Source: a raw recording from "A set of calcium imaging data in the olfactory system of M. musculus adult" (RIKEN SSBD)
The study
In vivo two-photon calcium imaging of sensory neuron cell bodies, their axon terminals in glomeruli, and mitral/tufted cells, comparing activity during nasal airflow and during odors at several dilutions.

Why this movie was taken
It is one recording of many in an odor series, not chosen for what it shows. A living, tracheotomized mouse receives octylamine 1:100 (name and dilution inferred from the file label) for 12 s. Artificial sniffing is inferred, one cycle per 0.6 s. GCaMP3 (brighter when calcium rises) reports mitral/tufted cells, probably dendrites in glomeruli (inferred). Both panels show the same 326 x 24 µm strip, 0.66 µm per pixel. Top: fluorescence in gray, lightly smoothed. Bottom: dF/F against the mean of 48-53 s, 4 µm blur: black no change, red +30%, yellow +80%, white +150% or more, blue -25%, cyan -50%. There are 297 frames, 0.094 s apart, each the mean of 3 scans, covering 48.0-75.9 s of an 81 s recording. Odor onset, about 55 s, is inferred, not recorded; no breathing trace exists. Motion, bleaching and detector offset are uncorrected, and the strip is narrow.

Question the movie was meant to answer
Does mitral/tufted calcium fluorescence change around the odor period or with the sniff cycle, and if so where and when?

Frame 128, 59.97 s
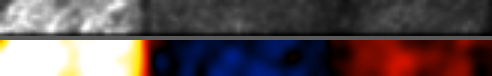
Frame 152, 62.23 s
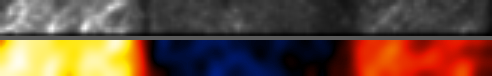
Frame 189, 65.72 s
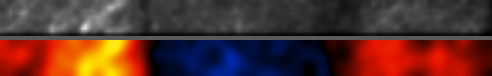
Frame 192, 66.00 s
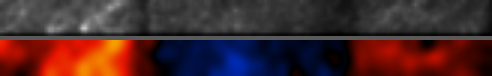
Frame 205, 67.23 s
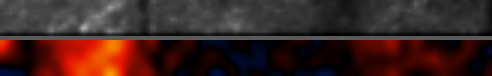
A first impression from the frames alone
A weakly responding seam divides the first responder into two units with different sniff phase, decay and after-response. Frames: at 59.88-61.48 s a narrow strip of weaker response lies between two regions above the map ceiling, close to where the notes place an abrupt phase step. During odor the outer half's pulses lead, while after odor the two halves pulse almost together. The outer half has the later recruitment and the higher plateau (about 230% versus 200%), yet it falls fastest and shows little re-excitation. Inference: two neighbouring glomeruli, or two driven compartments, explain this better than one graded input. The phase difference that exists only during odor suggests octylamine affinity or adaptation sets it, not fixed wiring or airflow delay. Blur and map saturation limit the exact position of the seam.

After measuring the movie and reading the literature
Two neighbouring responders hidden in one glowing patch
What looks like one odor-activated patch behaved, in all four recordings of this one spot, as two adjoining units: as the odor continues, one nearly keeps its timing in the sniff while the other slips later by about 20 ms every second.

Untested first: no structural image, other odor or dilution, or sniff trace was available, so whether these are two glomeruli, and why they differ, is inferred. All four trials show one field: one pair of units.

During octylamine the left of the strip lights up as one patch about 96 µm wide. Its time courses say it is two units. In 4 of 4 trials the part far from the gap leads the part near it by 91±5 ms at 57-60 s, 141±4 ms at 60-63 s and 207±17 ms at 63-66.5 s; cross-correlation agrees. The change falls at 36-46 µm in 12 of 12 trial-windows, and beats simulated gradients at the 95th percentile in all 12, though two early windows do not beat every simulation. Onset, late persistence and after-response change at 36-40 µm too. The border is sharp only late; at 60-63 s it spreads over 26-50 µm.

The first reader was therefore right about two units and roughly where they meet, but wrong about the landmark. The weak strip is centred at 48-50 µm, inside the inner unit and with mostly its time course; a similar dim patch lies near 78 µm. 'Falls fastest' is true only late, and after odor the outer half still leads by 47±22 ms, with weak pulses that spill-over could produce.

The more telling result is drift. On a fixed 0.6 s clock, outer bands slip by -1 to 10 ms per second (16 of 16 under 12) and inner bands by 17-26 (20 of 20 above 15). After odor the outer unit jumps to near the inner phase. Frame averaging, scan delay, motion or clock error should affect both neighbours, and synthetic fixed-phase pulses with the same decay, summation or saturation hardly drift. A fading rhythm mixed with a later one fits the inner amplitude poorly if the mix is linear, but freely varying weights cannot be excluded.

Two neighbouring glomeruli are the best explanation. The nearest paper opened finds onset timing specific to glomeruli (PMC6397951); the unequal slip is what I did not find in print. Subdivision of one glomerulus is not excluded: sister cells can differ (PMC5890244) and no septum is visible. The proposed cause, affinity or adaptation, is untested. The growing lag shows only that one fixed delay is not enough.

The probable source paper could not be opened. A wider field with labelled glomerular borders and a recorded sniff trace, across dilutions, would settle identity and the slip.

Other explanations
1. One glomerulus with two compartments or mitral/tufted populations (about 20%). For: no visible septum; sister cells can differ in timing (PMC5890244 a check, PMC6597857). Against: neuropil averages many dendrites, yet properties change together at one border with like drift on each side. Not excluded.

2. One input graded across space (about 5%). For: broad transition in some windows; plateau and decay vary inside the inner unit. Against: the gradient null and two separate ranges of drift.

3. Out-of-focus light, overlap or display smoothing. It probably makes the mixing zone and may explain the weak outer pulses after odor. It cannot create a 90-207 ms lag or unequal drift.

4. Decay shape, indicator summation or saturation. Fixed-phase pulses with a leaky integrator and a saturating readout drift by at most 0.6 ms/s. Under 0.3% of gray pixels are clipped in the frames sampled. The outer half, at similar brightness, lacks the slip.

5. Motion, scan delay, frame averaging or clock error (under 2%). A frame takes about 35 ms, three averaged make 94 ms, the same for both halves; a wrong clock would make both drift equally.

6. Inner slip as a fading odor rhythm plus a fixed later rhythm, within the inner unit. A linear mix predicts amplitude falling to 0.06-0.10, mostly 0.10-0.17 observed, and pulses stay near-sinusoidal (second harmonic at most 0.23 of the first inside). But freely changing weights can mimic any such rotation, and trial 21's amplitude does fall late. Open.

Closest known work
Nearest opened: PMC6397951 (passages): onset latency is glomerulus-specific in juxtaglomerular cells. Same: timing separates glomeruli. Differs: interneuron somata, onset only. Left as new: the unequal phase slip of two adjoining mitral/tufted units during a long odor.

- PMC6597857 (passages): artificial inhalation, varied mitral/tufted timing, including sister cells. Differs: single-inhalation averages, no 12 s drift.
- PMC8059884 (passages): glomeruli given the same odor differ in glutamate latency, adaptation and respiratory coupling. Differs: the passages read show no phase slip.
- PMC4672005 (passages): compares latency on first and seventh sniffs; adaptation resembles dilution. Nearest for the slip. Differs: single-unit spikes; median dilution shifts of 3-7.5 ms, far below the total slip here.
- PMC5890244 (passages): sister cells diversify for weak ligands; supports the one-glomerulus rival.
- PMC8369031 (passages): review; preferred phase shifts with inhalation frequency, not exposure time at a fixed rate.
- PMC3610170 (passages): glomerular mitral/tufted signals follow sniffs and habituate; no phase slip in the passages read.
- PMC3398873 (passages): tonic and phasic components under imposed sniffing in rats; no phase slip in the passages read.
- PMC2657066: not available. Iwata 2017: not opened.

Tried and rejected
- The weak strip as border: rejected; it lies inside the inner unit.
- Two-cluster K-means: uninformative in 3 of 4 trials, edge pixels took one cluster.
- Smooth phase gradient: worse than a step in 12 of 12 windows, tested against simulated gradients.
- Decay shape, summation or saturation as source of the slip: synthetic drift at most 0.6 ms/s.
- Clock error: rejected, the halves drift differently.
- Right-hand responder as an odor-period clock: too unstable during odor (+93 to -146 ms), steadier before and after.
- Left patch's pre-odor phase as its airflow phase: it differs from the after-odor phase by about 190-270 ms at very small amplitude, so I do not say the units return to an airflow phase.
- Linear two-rhythm account of the slip: too deep an amplitude dip, not strictly excluded.
- First mixing script crashed on plotting, rerun.

